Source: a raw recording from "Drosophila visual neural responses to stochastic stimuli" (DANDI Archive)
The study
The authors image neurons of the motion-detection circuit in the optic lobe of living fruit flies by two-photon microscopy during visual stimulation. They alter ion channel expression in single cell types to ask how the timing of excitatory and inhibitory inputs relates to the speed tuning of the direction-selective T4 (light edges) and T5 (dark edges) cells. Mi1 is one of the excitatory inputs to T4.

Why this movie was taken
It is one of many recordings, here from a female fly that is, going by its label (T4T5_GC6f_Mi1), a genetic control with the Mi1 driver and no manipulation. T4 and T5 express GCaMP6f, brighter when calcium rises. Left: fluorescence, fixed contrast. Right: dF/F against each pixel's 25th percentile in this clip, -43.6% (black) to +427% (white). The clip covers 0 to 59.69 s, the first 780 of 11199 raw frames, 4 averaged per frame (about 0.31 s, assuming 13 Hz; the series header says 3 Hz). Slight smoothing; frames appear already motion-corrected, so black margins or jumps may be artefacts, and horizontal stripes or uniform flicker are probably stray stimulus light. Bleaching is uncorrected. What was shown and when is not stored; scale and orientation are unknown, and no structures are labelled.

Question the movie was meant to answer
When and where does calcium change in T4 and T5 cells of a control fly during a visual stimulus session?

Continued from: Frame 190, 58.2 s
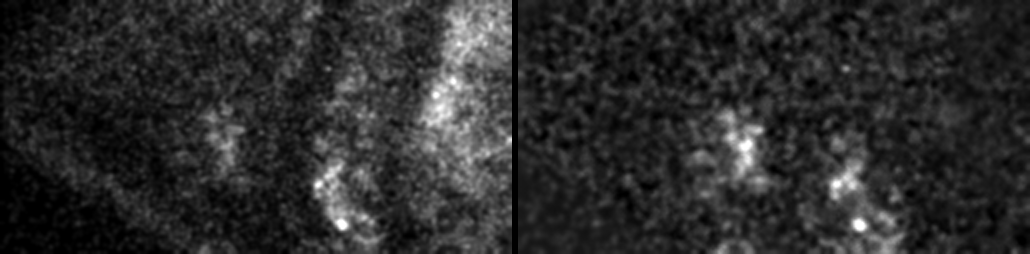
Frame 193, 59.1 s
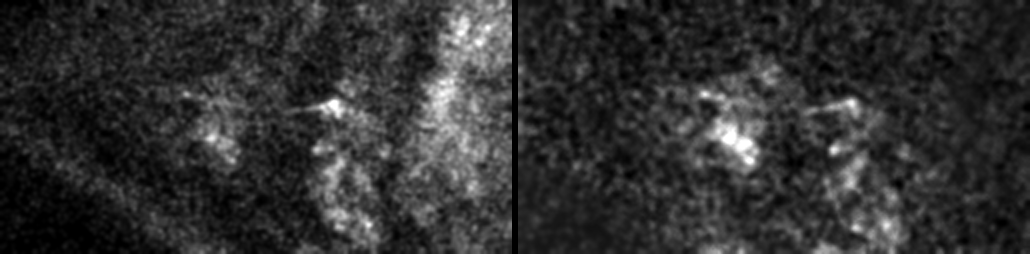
The sixth T4/T5 response is still being driven, but on the strand it passes away from the field edge. The curved process beside the spot there fills with calcium by 58.5 s, forming a small ring of probable terminals or branches. By 58.8 s GCaMP6f signal covers a larger loop, which then weakens. A strand spot farther from the edge, only faint at 58.8 s, is strong by 59.1 s, with a thin neurite reaching toward the dim zone.

The dim-zone cluster strengthens and tightens at 58.8 s and stays high at 59.1 s, so continued calcium entry is likelier than slow clearance. By then a short process and faint patches on its side away from the edge have joined in, and the end of the oblique band at the field edge has again more than doubled. This repeats the handover of 10.5 to 11.1 s, site for site, about 48 s later, which fits the same edge crossing the same receptive fields. The short process lies roughly in line with the neurite, so both may belong to one axon, but the gap between them is unlit.

The round spot on the dense band's margin peaked at about 60% above rest at 58.5 s and is declining, as it did at this stage of the first response.

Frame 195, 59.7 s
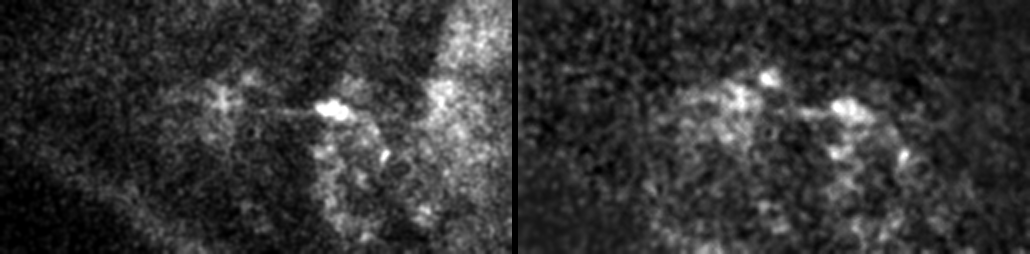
The sixth T4/T5 response keeps moving away from the field edge and is still under way when the clip ends. On the strand, calcium in the terminals or branches near the edge subsides, while the spot that took over at 59.1 s grows into a larger, brighter clump by 59.7 s. The dim-zone cluster shifts the same way: its former core weakens at 59.4 s and is largely replaced by 59.7 s by a branching patch farther along, beside a compact spot that came up at 59.4 s. These sites are those active at 11.1 to 12.0 s, in the same order, so the cells have probably met the same light-edge sweep twice.

The neurite breaks up at 59.4 s and looks different at 59.7 s, but the image shifts slightly in both frames. It follows the same path as the neurite of 11.7 s, which could be traced into the dim zone, so one axon joining the two sites remains possible.

A curved process also joins the clump to a small spot facing the dense band, the late-joining process of 11.7 s. In the dense band itself a second round spot rises by about 80%, as it did at 11.7 and 35.1 s, probably a cell body. Stray light is still climbing, so the sweep is not complete.

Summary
T4 and T5 dendrites compare inputs from neighbouring points in visual space. In other work, motion in a cell's preferred direction depolarises it, calcium enters, and GCaMP6f brightens with some lag. Here, after a brief widespread rise at 0.3 to 1.2 s, small groups of processes on the strand and in the dim zone responded against a quiet baseline: about 8.3 to 12.6 s, 22.5 to 28 s (two groups in succession), 32.3 to 37.8 s, 46.5 to 49.8 s, and from 56.6 s to the clip's end. Calcium usually climbed over up to a second and passed between neighbouring sites; individual sites cleared within about a second. Light leaking into empty space beside the tissue rose during the first, third and fifth of these responses, fell during the second and fourth, and was steady during the silences, in a 24 s cycle. Activity moved away from the field edge at 9 to 12, 22 to 27 and 57 to 60 s, and toward it at 34 to 37 s, as retinotopic drive by moving edges would. Fine neurites between strand and dim zone (11.7, 34.8, 47.4 s) suggest compartments of the same cells. The dense band is mostly silent, but two round spots in it rose by 40 to 80% whenever the light rose; they are probably cell bodies.

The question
The movie answers much of this. It shows when and where calcium changed, in the five periods above, with quiet at 3 to 8, 14 to 22, 29.5 to 32, 38.5 to 46 and 51 to 56 s. The frames at 12.0, 23.4, 34.8, 47.4 and 59.7 s show the different active sites, and 7.7 s shows rest. What drove the cells is not stored, but the stray light is a useful clue: two other control recordings show the same schedule of light and responses, so the timing is set by the stimulus and not by this fly. Brightening phases probably drove T4 and darkening phases T5, since T4 answers brightness increments and T5 decrements [PMC5582866]. The oblique band responded clearly only in brightening and the far corner only in darkening, so they may hold T4 dendrites in the medulla and T5 dendrites in the lobula, and the strand, active in both, the terminals in the lobula plate. These names are inferences. Direction and speed tuning cannot be read from this clip.

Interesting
First, the sequence at 57 to 60 s repeats that of 9 to 12 s, site for site, 48 s later, including the late process facing the dense band. The same cells probably met the same stimulus twice. I am fairly sure; aligning the full recording to the stimulus log would settle it.

Second, the cells were silent through long steady light at 14 to 21 and 38 to 45 s, although the raw field stayed brighter. This shows both that T4/T5 need change or motion and that stray light can pass for a small calcium rise. I am confident of the offset; subtracting it from every frame would test faint responses.

Third, if the round spots are cell bodies, their rise with brightening only would mark them as T4, since both cell types' bodies mix in the lobula plate rind [PMC4496578]. I am sure that they rise, less sure what they are. A nuclear marker and single-cell labelling, with light and dark edges shown separately, would tell.

